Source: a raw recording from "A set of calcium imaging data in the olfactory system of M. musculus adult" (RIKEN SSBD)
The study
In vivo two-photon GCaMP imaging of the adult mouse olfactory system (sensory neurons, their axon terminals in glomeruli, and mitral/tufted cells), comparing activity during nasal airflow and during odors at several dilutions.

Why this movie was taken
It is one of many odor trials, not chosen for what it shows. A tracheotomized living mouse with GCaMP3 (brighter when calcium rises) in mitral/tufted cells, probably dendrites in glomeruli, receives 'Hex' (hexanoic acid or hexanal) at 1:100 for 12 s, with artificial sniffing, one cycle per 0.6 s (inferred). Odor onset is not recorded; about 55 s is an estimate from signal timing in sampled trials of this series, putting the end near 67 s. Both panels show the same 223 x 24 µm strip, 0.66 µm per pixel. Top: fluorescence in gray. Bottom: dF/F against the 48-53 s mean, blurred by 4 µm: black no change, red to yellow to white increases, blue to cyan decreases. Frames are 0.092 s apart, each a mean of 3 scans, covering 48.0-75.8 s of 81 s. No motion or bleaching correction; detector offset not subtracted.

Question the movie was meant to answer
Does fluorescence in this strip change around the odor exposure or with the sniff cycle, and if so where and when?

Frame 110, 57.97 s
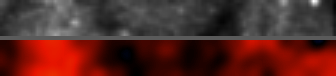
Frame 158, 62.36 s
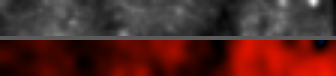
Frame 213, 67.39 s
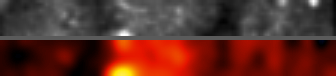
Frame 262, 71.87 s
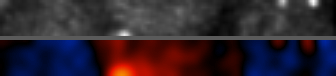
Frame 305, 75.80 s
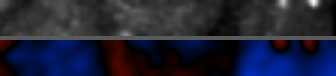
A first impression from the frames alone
A nearly silent glomerulus ramps late and surges about 12 s after the response begins, when a 12 s odor should end. Seen: middle tufts stayed about 5% above baseline while left and right tufts answered the first odor sniff. They ramped from about 60.5 s, surged from 35% at 67.39 s to 70% at 68.39 s, then decayed over seconds. The notes report the steepest rise 12.0-12.5 s after onset in all four trials. Inference: a slow facilitating input plus an offset component, either release from inhibition or relief of blocked or suppressed sensory input as odor thins. The right tufts stayed odor-driven until about 69.7 s, so the surge would have to follow the start of dilution, not complete odor removal. A slow process that happens to peak at 12 s is not excluded, because duration never varied.

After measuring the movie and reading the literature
Silent smell unit surges around odor's expected end
In a mouse given an odor said to last 12 seconds, one patch of smell-relay dendrites was nearly silent at first, slowly became active, and then surged about 12 seconds after the response began in 4 of 4 trials, but whether the odor's end caused the surge was not tested.

The tests that would decide the cause could not be run. No available trial changes odor duration, omits odor or records the valve. What follows therefore establishes a time course, not its trigger.

Three patches of mitral/tufted dendrites, probably parts of three glomeruli, lie in this strip. The outer two begin responding at about 55.1 s. The middle one barely does: its early 5% rise is probably stray light, since the dark gap rises 8-10% while the patch's brightest structure changes about 1%. It then ramps, accelerates at about 67 s, peaks near 68 s and decays within seconds.

This occurs in 4 of 4 trials. Each reaches 50-62%, where the extended ramp predicts 29-34%. The surge is 2 to 5 times steeper than any earlier one-second stretch, not tenfold as I first wrote. Drift is at most 0.39 um in all four, too little to matter, and the separately rendered gray panel shows the same surge. Averaging, blur and baseline division cannot create it.

Is it an OFF response? The steepest rise falls 12.1-12.3 s after onset in 4 of 4, matching the stated exposure. In the bright spot the ramp starts at times differing by about 3 s, while the surge starts within 0.5 s. This suggests an outside trigger, but the spot's surge-start intervals are wide in 3 of 4. Over the whole patch, ramp onset is too poorly determined to support the same argument. The surge starts slightly before 12.0 s in 3 of 4, within error. The neighbours fall together in only 1 of 4, and in trial 5 the right one rises. The right patch stays up until 69-70 s, so an OFF trigger would have to be the start of thinning. I lower an offset-triggered component to about 65%, with an intrinsic slow process at about 25%. Release from inhibition and recovery of blocked sensory input are both untested.

The nearest opened work is Homma and colleagues (PMC3578271): by varying duration they showed that juxtaglomerular OFF cells follow odor removal, and 2% of 91 responding glomerular regions were OFF. Adam and colleagues (PMC4219419) describe slow-rising mitral responses and occasional off-responses; Moran and colleagues (PMC8059884) describe slow facilitating glutamate input, including with hexanoic acid. What may remain new is the ramp and late surge together in one dendrite patch: one patch, one odor, probably one animal. The likely source paper was not readable and may plot it.

The decisive test is to vary duration while recording odor in the airflow. If the surge moves with odor offset, it is an OFF response; if it stays at 12 s, it is not.

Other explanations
1) Intrinsic slow process reaching a threshold about 12 s after onset: about 25%. For: constant duration, a ramp leading in, surge start before 12.0 s in 3 of 4. Against: variable ramp start in the spot with a similar surge start (n=4, imprecise).
2) Valve, flow or solvent transient at switching: about 7%. For: the neighbours follow airflow before odor, and trial 1 has an abrupt shared dip. Against: no comparable middle transient at onset switching in 4 of 4. Needs blanks.
3) Motion or focus: under 2%; 1.1 um gives 5%. Axial shift was not measured directly, but the effect is confined to one patch and repeats.
4) Neighbour light: under 2% for the surge; it probably explains the early 5%.
Sub-mechanism: release from inhibition by the left patch fits the ramp growing as the left patch adapts (0.50 to 0.05 in the main movie), but this is correlation only, and the left patch is already low before the surge.

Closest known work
Nearest: PMC3578271 (Homma 2013, passages opened). Juxtaglomerular OFF cells whose latency followed odor duration; 2% of 91 responding glomerular regions were OFF. Same: glomerular OFF signals in mouse. Differs: non-specific dye, 2 s pulses, no preceding ramp in the passages read; it varied duration, which this dataset does not.
PMC4219419 (Adam 2014, passages opened): long odors give slow-rising or persistently increasing mitral cell responses, and mitral cells occasionally show off-responses; none in almost 1000 external tufted cell-odor pairs. Differs: single cells.
PMC8059884 (Moran 2021, passages opened): slow facilitating glutamate input to mitral/tufted dendrites, an example with hexanoic acid, and slow responses in weakly responsive glomeruli at high concentration. Differs: short presentations (2 s, or 3-4 s), no offset surge in the passages read.
PMC6397952 (passages opened): mitral/tufted cells selective for concentration decreases. Differs: spikes of single cells.
PMC8127944 (passages opened): analysis includes 1 s after the plume because inhibition can cause rebound in tufted cells.
PMC3610170 (passages opened): apparent offset responses from sniff bursts in awake mice; sniffing here is inferred to be artificial, and the sniff rhythm continues through the surge.
Left as new: slow ramp and late surge in one M/T dendrite patch, if OFF.

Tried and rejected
Rejected as the source of the surge: drift (4 of 4 trials), patch saturation, repeated frames, neighbour light, simple ramp continuation.
Processing: each frame averages 3 scans, dF/F is blurred by 4 um and divided by a 48-53 s mean without offset subtraction. Blur can spread light over a few micrometres and smooth the surge start by about 0.1 s; offset affects percentages. None can create a rise lasting seconds in one patch, and the gray panel, without that blur or baseline, shows it too. The strip is 24 um high, so it covers only part of a glomerulus; the excerpt covers 48.0-75.8 s of 81 s and includes the return to baseline.
Failed or adverse: neighbour marker of valve closure in only 1 of 4; my earlier timing-precision argument did not hold for the whole patch when uncertainty was estimated. Sniff-phase lag was measured but is small, noisy and not used.

